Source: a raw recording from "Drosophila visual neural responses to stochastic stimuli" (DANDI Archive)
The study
The authors manipulate ion channel expression in single cell types of the fly's motion-detection circuit, and ask how the timing of excitatory and inhibitory inputs relates to the speed tuning of the direction-selective T4 (light-edge) and T5 (dark-edge) neurons.

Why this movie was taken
It is one of many recordings, not chosen for its content, so it may be uneventful. By its label (T4T5_GC6f_Slo) it is a genetic control: a slo overexpression transgene with no target cell type. A living female's optic lobe is imaged by two-photon microscopy (930 nm). T4 and T5 carry GCaMP6f, brighter when calcium rises. Left: fluorescence, fixed contrast. Right: dF/F against each pixel's 25th percentile in this clip, black -35.5% to white +228.2%, dim pixels damped. The clip covers 0 to 59.69 s in 195 frames, 4 raw frames averaged each (about 0.31 s), assuming 13 Hz; the series header says 3 Hz, taken as an error. It is the first 780 of 12762 raw frames, smoothed by 1 px and enlarged 2x. Frames appear already motion-corrected, so black margins and jumps may occur; bleaching is uncorrected. Visual stimuli were used, but their identity and times are not stored. Stripes or uniform flicker are probably stray stimulus light. Scale is unrecorded; orientation may be rotated or mirrored.

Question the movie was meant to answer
Does calcium in T4 and T5 neurons of this control fly change during the session's opening period, and if so, where, when and for how long?

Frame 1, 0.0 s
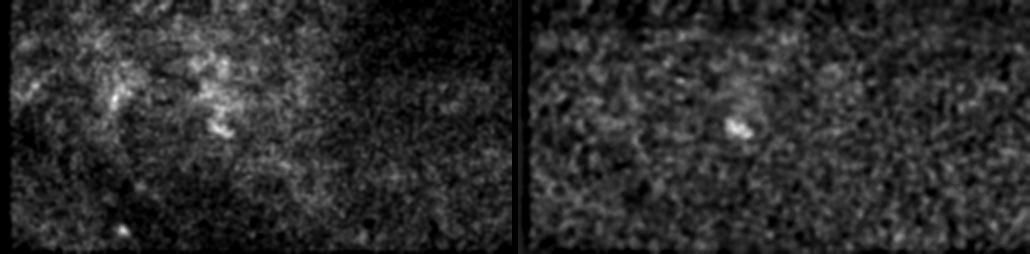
T4 and T5 neurons compute local motion direction in the fly's optic lobe. Work elsewhere shows that T4 dendrites sample light-edge signals in the medulla and T5 dendrites dark-edge signals in the lobula. On each small dendrite, excitation and inhibition from neighbouring points in visual space arrive with different delays, so one direction depolarises the cell best. Both types send axons to the lobula plate, where four layers each represent one direction. Calcium entering during depolarisation brightens GCaMP6f, so the reporter follows activity indirectly and more slowly than voltage.

The study changes channels in single cell types to shift this timing. Slo is a calcium-activated potassium channel that helps repolarise neurons, but with no target cell type here, the circuit should be close to normal.

At the start, most of the T4/T5 neuropil sits near its resting calcium level, with patchy, dim fluorescence and only grainy dF/F. One small cluster of processes is the exception: it is bright in both panels, so its calcium is probably above its own baseline, perhaps in one or a few terminals or dendrites. A second bright spot, near the neuropil's edge, has no matching dF/F rise, which fits strong expression or steady resting calcium. Whether a stimulus or spontaneous activity drives the active cluster cannot be told yet.

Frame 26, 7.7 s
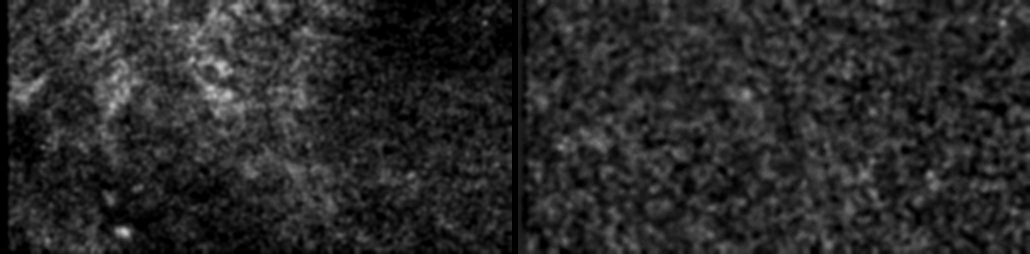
The active cluster returns to baseline within about a second: its dF/F rise is down to a quarter by 0.6 s and gone by 1.2 s. Such a fall fits a brief calcium transient, with calcium pumped or buffered away after depolarisation ends, at a pace GCaMP6f can follow. A small tissue shift at the start could also have contributed.

Meanwhile a second group of processes at the neuropil's upper margin brightens from 0.3 s, peaks at 1.2 s as short parallel strands seen in both panels, and is near rest by 1.8 s. These may be neighbouring T4/T5 arbors responding to a different point in visual space. This margin then reactivates briefly: weakly at 2.5 and 3.4 s, and more clearly at 4.6 s in an adjoining strand. Because the strands lie at the field's edge, brain movement could also bring bright processes into view, although the steady spot barely shifts at 1.2 and 4.6 s.

Elsewhere the neuropil stays near rest to 7.7 s. The lone bright spot persists without a sustained dF/F rise, supporting steady resting fluorescence. Local, repeated events at one margin do not by themselves reveal whether a stimulus drove them.

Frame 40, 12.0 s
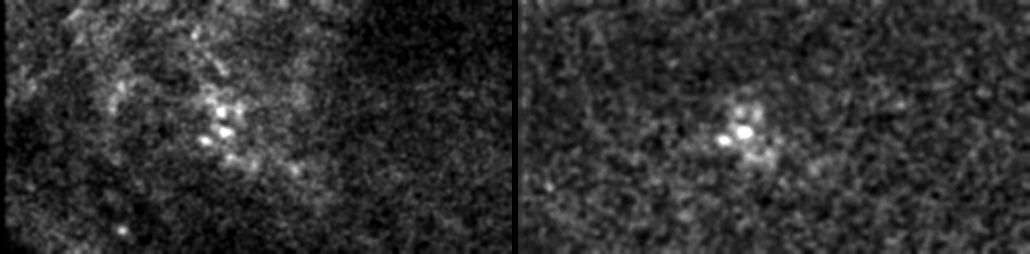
T4/T5 activity enters at the neuropil's lower edge and moves inward. Processes at the field's lower margin brighten at 11.1 s and fade by 11.4 s, a faint band further in rises at 11.7 s, and at 12.0 s a compact group well inside the neuropil becomes strongly active, with two very bright spots and several dimmer ones around them. Successive sites along one axis, each active for a frame or two, fit neighbouring cells depolarised in turn, with voltage-gated calcium channels opening in each. A stimulus crossing adjoining receptive fields could do this, though the first step rests on processes at the margin and a spontaneous sequence is not excluded.

The inner group overlaps the cluster that was active when the recording began, so this site responds twice. Its spots are probably boutons or dendritic branches of one or a few neighbouring cells. Because the steady bright spot keeps its place and most of the neuropil does not brighten, a local calcium rise is likelier than tissue movement.

Earlier, strands at the upper margin brighten at 8.0 s and again, more strongly, from 9.2 to 9.8 s, then fade by 10.5 s. Repeated activity is plausible there, though movement at the field's edge could contribute.

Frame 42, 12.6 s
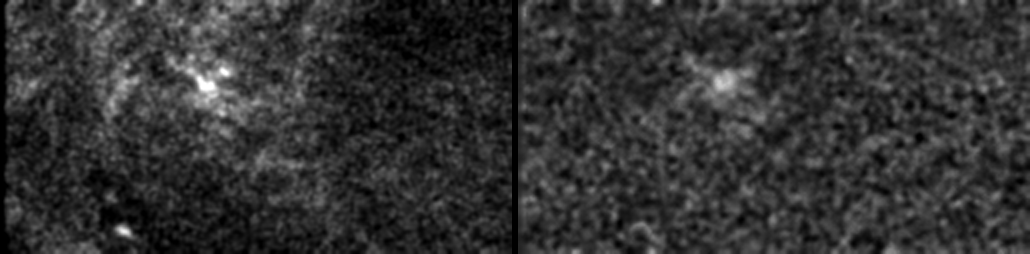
The front of T4/T5 activity keeps moving in the same direction, from the neuropil's lower edge toward its upper part. At 12.3 s the group first seen at 12.0 s is still strong and a patch just above it joins; by 12.6 s the group has fallen to about a third while the patch remains the main site above baseline. Newly active, weakening and recovered sites thus lie in order along one line, and each is active for well under a second, which fits brief calcium entry followed by clearance and GCaMP6f decay.

Since 11.1 s the active centre has crossed about 60% of the field's height in 1.5 s at a fairly even pace. The optic lobe maps visual space onto neighbouring columns, so an edge moving across adjacent receptive fields would produce this. A spontaneous travelling sequence would look alike.

The steady spot keeps its place but brightens a little by 12.6 s, so a small focus shift may alter the shape of the patch. It cannot readily explain an orderly advance over five steps.

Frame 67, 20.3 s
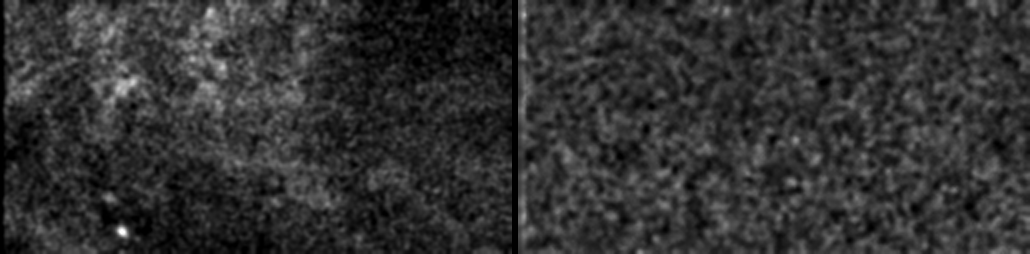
The T4/T5 processes fall quiet: the patch still active at 12.6 s is near baseline by about 13 s, and no clear local calcium rise follows in any averaged frame up to 20.3 s. Counted from 11.1 s, the travelling episode lasted about 2 s, and its end fits calcium clearance and GCaMP6f decay after depolarisation stopped at the last site. No process further along lights up, so the drive probably stopped or left the cells imaged.

The neuropil keeps patchy fluorescence without matching dF/F, probably resting calcium and uneven reporter expression or process density. A faint, even brightening that began with the episode persists outside the labelled neuropil; it is probably stimulus light, not calcium, and it would fit a screen that has become brighter.

In other recordings, T4 and T5 respond selectively to motion of brightness changes (PMC5582866), so silence under steady light is what these cells should show. A pause in spontaneous activity would look the same.

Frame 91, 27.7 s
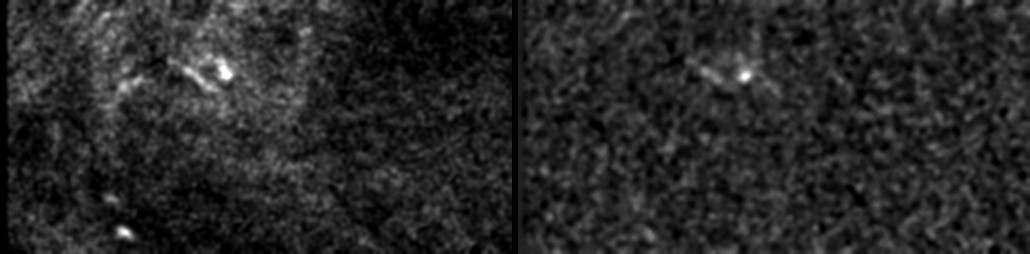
T4/T5 activity resumes after the lull, in one small set of processes after another. At 22.8 s a single thin neurite lights up along its length below the dense neuropil, where the reporter is otherwise sparse, and stays active to 23.4 s. It may be an axon or connecting fibre carrying a brief calcium rise. By 24.0 s it is dark, and a short segment nearer the neuropil is above baseline.

At 24.3 s a swelling on the neuropil's lower border becomes strong, and by 24.9 s processes near the upper margin and a branched group inside the neuropil have joined. The order runs from the lower side upward, as at 11.1-12.6 s, but the sites are too few and scattered to prove a moving front.

The branched group peaks at 25.2 s, is at rest by 25.8 s, and returns weakly from 26.2 s, building by 27.7 s to a strand ending near a bright, bouton-like spot. This probably reflects two bouts of calcium entry in the same or adjoining cells.

The steady spot dims around 24.0 s, so a focus shift could shape that moment. Most neighbouring processes stay at rest, so any drive is local.

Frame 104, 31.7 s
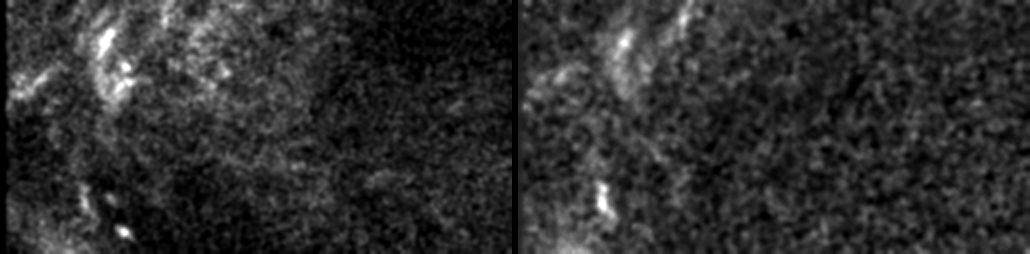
The first burst ends and, after a short quiet spell, a much wider set of T4/T5 processes becomes active together. In the branched group, calcium peaks at a different site by 28.3 s, where a swelling between the strand and the earlier bouton-like spot becomes strongest. By 28.9 s a dim loop of processes remains, and by 29.5 s it is nearly at rest. This bout outlasts a second, perhaps because adjoining branches or cells were active in overlapping turns.

At 30.5 and 31.1 s no site stands out. Then, within about 0.6 s, calcium rises in a curved band of neuropil, strands at the upper margin and a short neurite beside the steady spot. The steady spot keeps its place and brightness, arguing against a large focus shift, though local tissue distortion remains possible. The group active earlier stays near baseline, so different cells are probably engaged. Such near-synchrony would fit shared drive, perhaps a wider stimulus, but coordinated spontaneous activity is not excluded.

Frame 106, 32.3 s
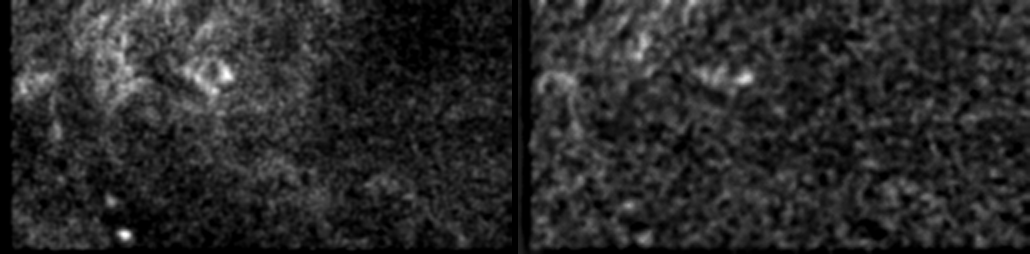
The wide activation breaks up within about 0.6 s, and the calcium signal moves to other T4/T5 processes. By 32.0 s the curved band and the short neurite have fallen by half or more, while a process at the neuropil's side margin and strands at the upper margin are strongest. By 32.3 s the side process has weakened to a faint loop with a thin fibre, the neurite is lost in noise, and a small ring of processes deeper in the neuropil brightens, most on one side. The ring occupies the site of the strand and loop active at 27.1-29.2 s, so the same cells are probably responding again. Brief calcium entry in different cells, followed by clearance, could produce this sequence, as could a stimulus crossing neighbouring receptive fields.

Brain movement is a serious alternative at 32.0 s. The steady spot is displaced there, and it and its small companion rise in dF/F, then largely recover, while the motion-correction margins widen. My use of the steady spot against a focus shift at 31.7 s therefore carries less weight. The ring, which lies away from the margins and rises as the spot recovers, is the most convincing local calcium rise.

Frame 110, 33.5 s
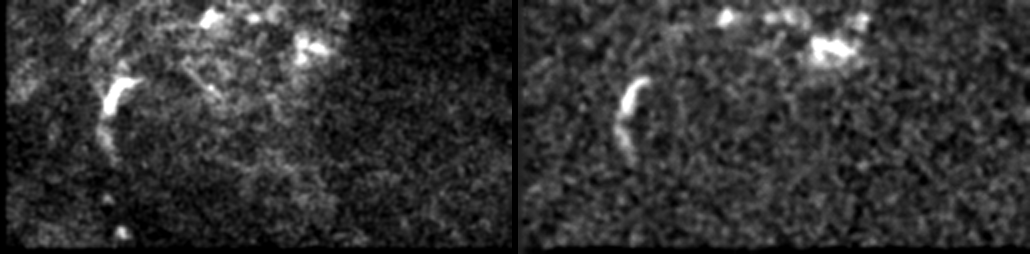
Several separate T4/T5 processes become active almost together after a brief return to rest. The ring's calcium signal shrinks to an arc with one bright swelling by 32.6-32.9 s and is close to baseline at 33.2 s, so that bout lasted under about a second. By 33.5 s, within one averaged frame, calcium rises strongly in a curved neurite leaving the lower edge of the dense neuropil, in a branched cluster at the neuropil's far side and in several spots along its upper margin. The ring and most of the neuropil stay near rest.

Movement explains this onset less well than the event at 32.0 s: the steady spot keeps its place without a dF/F rise, and the curved neurite brightens where dim processes were already visible. Such distant sites probably belong to different cells, so a shared drive, such as a stimulus reaching several receptive fields, is plausible. Coordinated spontaneous activity would look the same. The neurite may be an axon or main branch.

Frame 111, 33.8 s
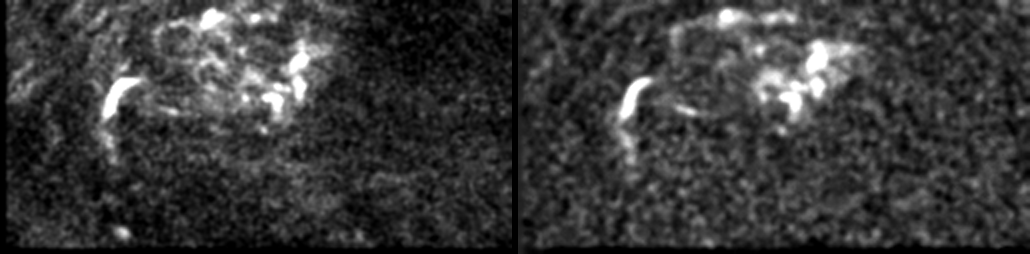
The T4/T5 response is spreading: within one averaged frame (about 0.3 s), calcium rises in processes next to the far-side cluster that were at rest at 33.5 s. Within that cluster, the outer arm weakens while the inner part stays strong, and several new swellings brighten deeper in the neuropil, with dimmer branches beside them. These are probably boutons or dendritic branches of adjoining cells, recruited slightly later than the first. A stimulus crossing neighbouring receptive fields could produce that order, but so could staggered spontaneous activity, and one step gives no reliable direction.

The curved neurite stays active, so its calcium entry continues or has not yet been cleared, and a short thin fibre beside it joins in. The upper-margin processes also remain above baseline. The steady spot keeps its place without a dF/F rise, but it dims slightly and its small companion fades. A slight focus shift may thus alter the cluster's shape, though it explains the many new bright sites poorly.

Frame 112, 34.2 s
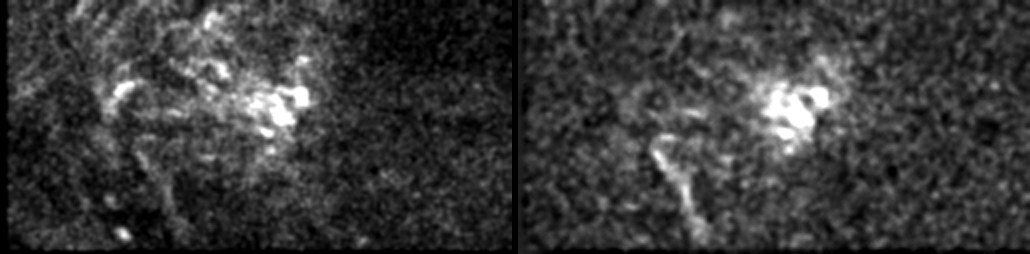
T4/T5 activity moves on another step within one averaged frame (about 0.3 s). In the far-side cluster the outer processes fade, while adjoining inner branches strengthen and fill in, so more dendrites or boutons in this patch are joining the response, again further from the upper margin. A stimulus moving across neighbouring receptive fields could do this, as could staggered spontaneous activity.

Calcium falls to about a quarter of its rise in the curved neurite and to about 40% in the upper-margin processes, where recruitment began. This is fast for GCaMP6f, but the cluster active at 12.3 s lost about two thirds of its rise in one frame too, so ordinary clearance and reporter decay can account for most of the drop. The curved neurite remains visible with a weak dF/F rise, which also favours real decay over its leaving the focal plane. The steady spot's companion has reappeared, so a small focus shift may contribute.

A thin fibre below the dense neuropil now lights up along much of its length. Depolarisation spreads quickly along a neurite, so calcium channels along an axon or connecting fibre could open almost together.

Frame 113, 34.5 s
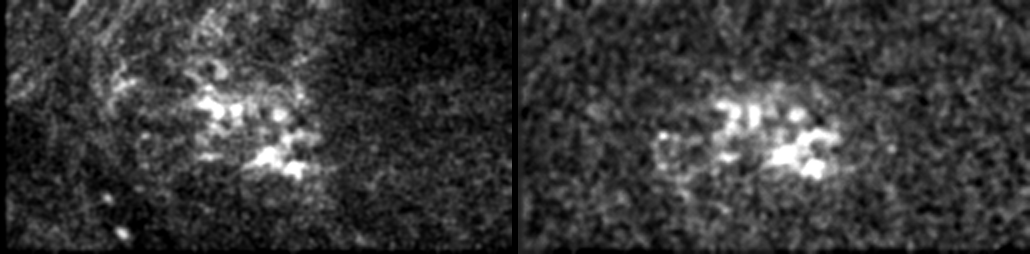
T4/T5 activity advances again within one averaged frame (about 0.3 s), now along a broad front. Most of the far-side cluster falls close to baseline, leaving one distinct swelling, while branches just below it become strongly active. Toward the dense neuropil, separate swellings that were near rest at 34.2 s also brighten in both panels. These are probably dendritic branches or boutons of adjoining cells. The two sets lie side by side across the direction of travel, the far-side set slightly ahead, and both are further from the upper margin than the sites active before them. A single slanted front, such as an edge crossing neighbouring receptive fields, could therefore recruit both; a spontaneous travelling sequence remains possible.

The thin fibre fades to roughly half its calcium rise or less, as expected from clearance and GCaMP6f decay, while a faint ring of processes beside its upper end rises slightly. The steady spot and its companion keep their places, so the cluster did not simply slide sideways. Resting texture elsewhere in the neuropil changes a little, so a small focus shift may alter the cluster's outline, but it is not needed to explain the step.

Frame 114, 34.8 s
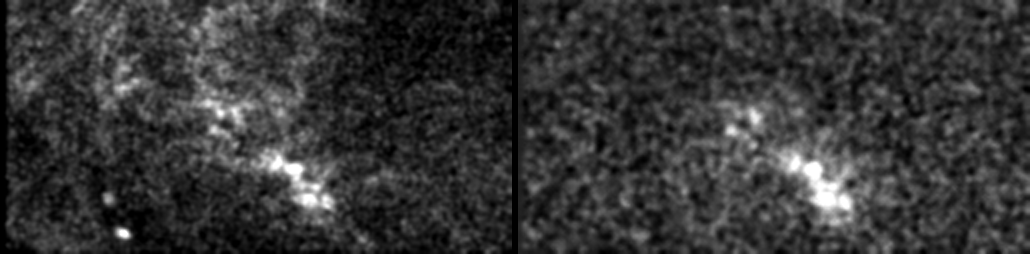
T4/T5 activity advances along the far-side patch, while the group toward the dense neuropil switches off. Two sites strongly active at 34.5 s still carry raised calcium, but the arched branch above them falls close to baseline and a chain of swellings beyond them, near rest one frame ago, becomes very bright in dF/F. Because old and new sites overlap, this looks like recruitment of adjoining dendrites or boutons. Since 34.2 s, the active front in this patch has moved the same way twice, which strengthens the case for neighbouring cells being driven in turn, perhaps by a moving stimulus. A spontaneous sequence is not excluded.

In the neuropil group, only a few weaker swellings stay above baseline, probably as calcium is cleared and GCaMP6f decays. The steady spot and its companion hold their places without a dF/F rise, which argues against a whole-field slide, though local tissue distortion could still exaggerate the shift.

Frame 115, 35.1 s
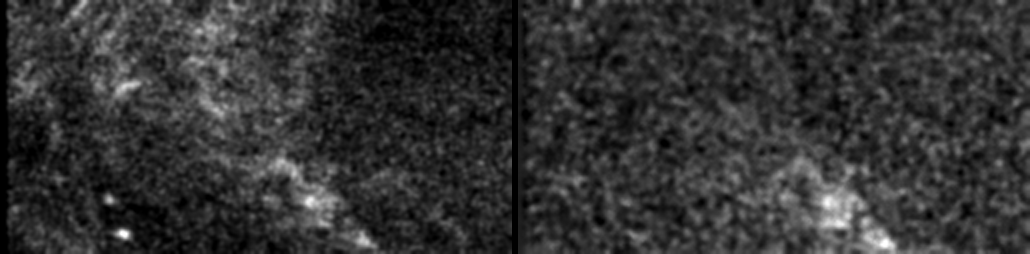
Calcium activity moves one more step along the far-side patch, in the same direction as before, while the T4/T5 processes behind the front recover. The two sites active since 34.5 s fade to a dim arch. The chain of swellings recruited at 34.8 s weakens but stays clearly above baseline, and processes just beyond it, near the field's lower edge, become bright in both panels. The remaining swellings toward the dense neuropil return to rest.

This graded order, with fading, weakening and newly active sites side by side, fits brief calcium entry in adjoining cells driven in turn, with clearance following behind. Since 33.5 s the active centre has advanced at every averaged frame, five steps of nearly equal length, crossing about two thirds of the field's height in 1.5 s. The front at 11.1-12.6 s ran along the same axis the opposite way and at a similar speed. Such even motion in both directions is what an edge or bar swept across neighbouring receptive fields would give, and it is harder to expect from spontaneous activity.

The steady spot and its companion stay in place, again arguing against a whole-field slide, though the newest site lies at the field's edge.

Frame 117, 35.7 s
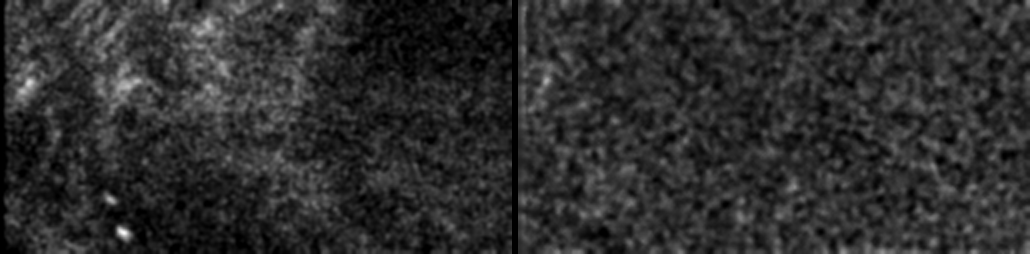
The T4/T5 sequence ends, and the far-side patch returns to rest within about 0.6 s. The most recently recruited processes recover last: at 35.4 s the arch and most of the swelling chain are near baseline, while the chain's lower end and the processes at the field's edge still carry a weak dF/F rise, gone by 35.7 s. This order fits the earlier front, with calcium clearance following recruitment. No further site lights up ahead, so the drive probably stopped or moved to cells outside the imaged field.

Counted from 33.5 s, the whole episode lasted about 2 s, although most individual sites were active for under a second. That favours successive brief responses over sustained calcium entry in one group.

A process at the neuropil's side margin brightens by 35.7 s, but its dF/F barely exceeds noise and movement could explain it there. The steady spot and its companion stay in place, so the patch's fading is probably real recovery.

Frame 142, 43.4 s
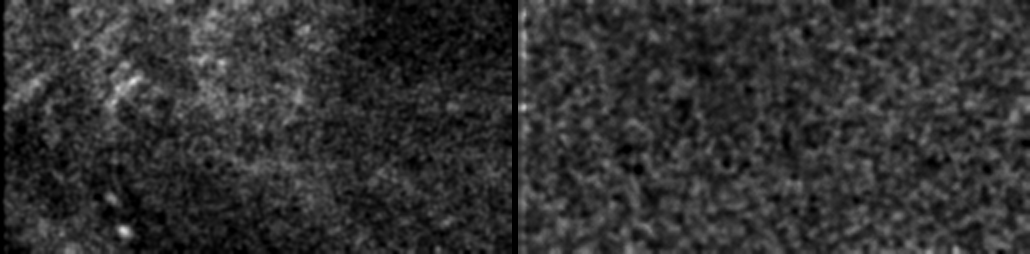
T4/T5 neurons fall quiet again after the travelling episode, with one exception at the neuropil's side margin. The process there, only marginal in my last note, stays above baseline with fluctuations for about 3 s, is strongest at 38.2 s in both panels, and is near rest by about 39 s. A weaker rise peaks at 40.3 s and is gone by 42.2 s. This outlasts most events so far and could be sustained or repeated calcium entry in one neurite. The steady spot dims and shifts slightly over the same seconds, so tissue or focus movement may contribute. However, a similar dimming and shift at 6-7 s brought no such rise at this margin, so movement alone is a poor explanation.

The far-side patch and the dense neuropil show no clear local rise in any averaged frame, so this lull is real at about 0.3 s resolution. Their resting fluorescence persists, which argues against wholesale loss of focus. Light outside the labelled neuropil is again raised, as in the lull after 13 s. An absence of moving edges on a brightened screen would fit, as would a pause in spontaneous activity.

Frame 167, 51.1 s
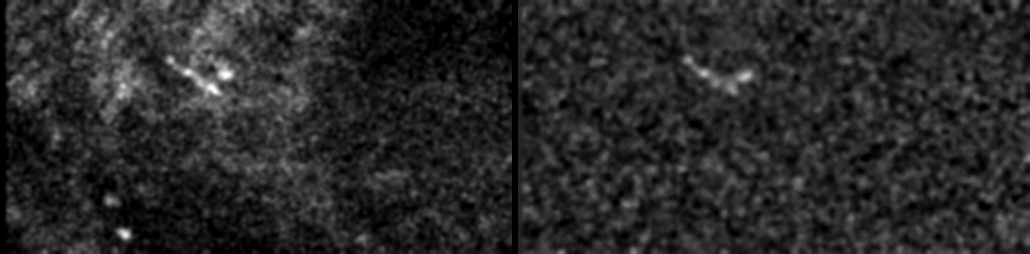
T4/T5 neurons leave the lull, and another front crosses the far-side patch. A cluster at the neuropil's far edge becomes active at 45.8 s, a second site just below joins it at 46.2 s, weaker sites further on follow at 46.5-46.8 s, and at 47.1 s a strand and a swelling near the field's lower edge are very bright. All are at rest by 47.7 s. The active centre covers about 60% of the field's height in 1.2 s, in the direction and at about the speed of the front at 33.5-35.1 s, although fewer processes respond. A stimulus again crossing neighbouring receptive fields is the likeliest cause.

As the front ends, a neurite between the neuropil and the steady spot lights along its length at 47.1 s and stays raised, unevenly, to 48.6 s. It lies where the thin neurite was active at 22.8 s and is probably the same one. One distant swelling is also bright at 47.4 s.

A swelling in the dense neuropil responds on either side of the front, at 44.6-45.8 s and 47.7-48.9 s. Weak dF/F nearby from 49.5 s becomes a beaded strand with a bouton-like spot by 51.1 s, at the same site as the 27.7 s group, so probably the same cells reactivate.

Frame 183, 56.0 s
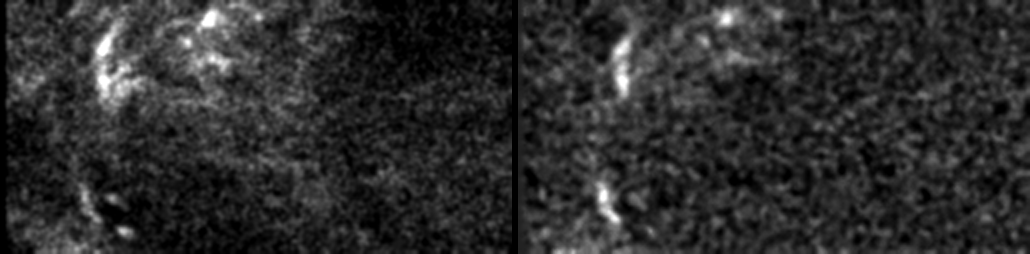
T4/T5 activity in the beaded group peaks and drains away, then a wider set of processes becomes active. At 52.0 s calcium is higher along the strand and in the bouton-like spot. By 52.6 s the strand is nearly at rest, leaving a loop that fades through 53.5 and 54.5 s to baseline by 55.1 s. Counting from 49.8 s, this outlasts most earlier events, probably because adjoining branches or cells take overlapping turns.

By 56.0 s calcium has risen strongly in a curved neuropil band, a short neurite beside the steady spot and processes near the upper margin. As described at 31.7 s, a similar set followed a similar strand-and-loop bout, about 24 s earlier. One repeat of this order makes a recurring stimulus more plausible than independent spontaneous events, but does not prove it. The steady spot and its companion look elongated, with a weak dF/F rise near the companion, so recurring brain movement may contribute.

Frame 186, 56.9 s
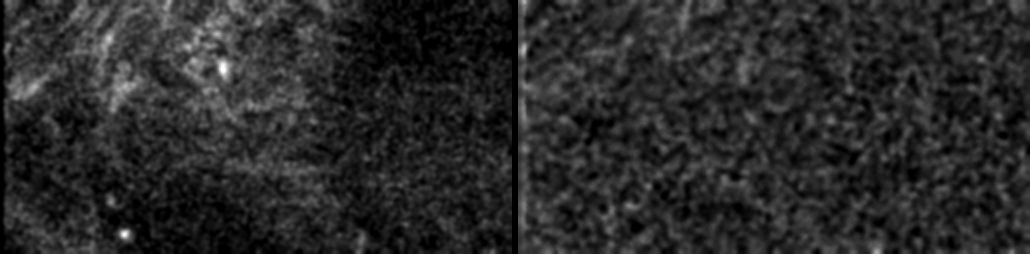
The wide T4/T5 activation breaks up in a staggered order and is back near baseline by 56.9 s. Calcium falls first in the short neurite beside the steady spot and in the lower part of the curved band, both much weaker by 56.3 s while the upper band stays strong. By 56.6 s that too is fading, as a process at the neuropil's side margin and a different upper-margin strand brighten for about one averaged frame. This fits brief calcium entry in different cells, each followed by clearance.

The same handover, from band and neurite to side process and upper strands, occurred at 31.7-32.0 s. The repeat after about 24 s therefore now covers several steps, strengthening the case for a recurring stimulus, although the deeper ring seen at 32.3 s has no clear counterpart so far. The steady spot holds its place, but its companion fades, so movement may exaggerate the side-margin event. Two bouts are still too few to fix an interval, and the travelling fronts at 11.1, 33.5 and 45.8 s show that events of other kinds come between them.

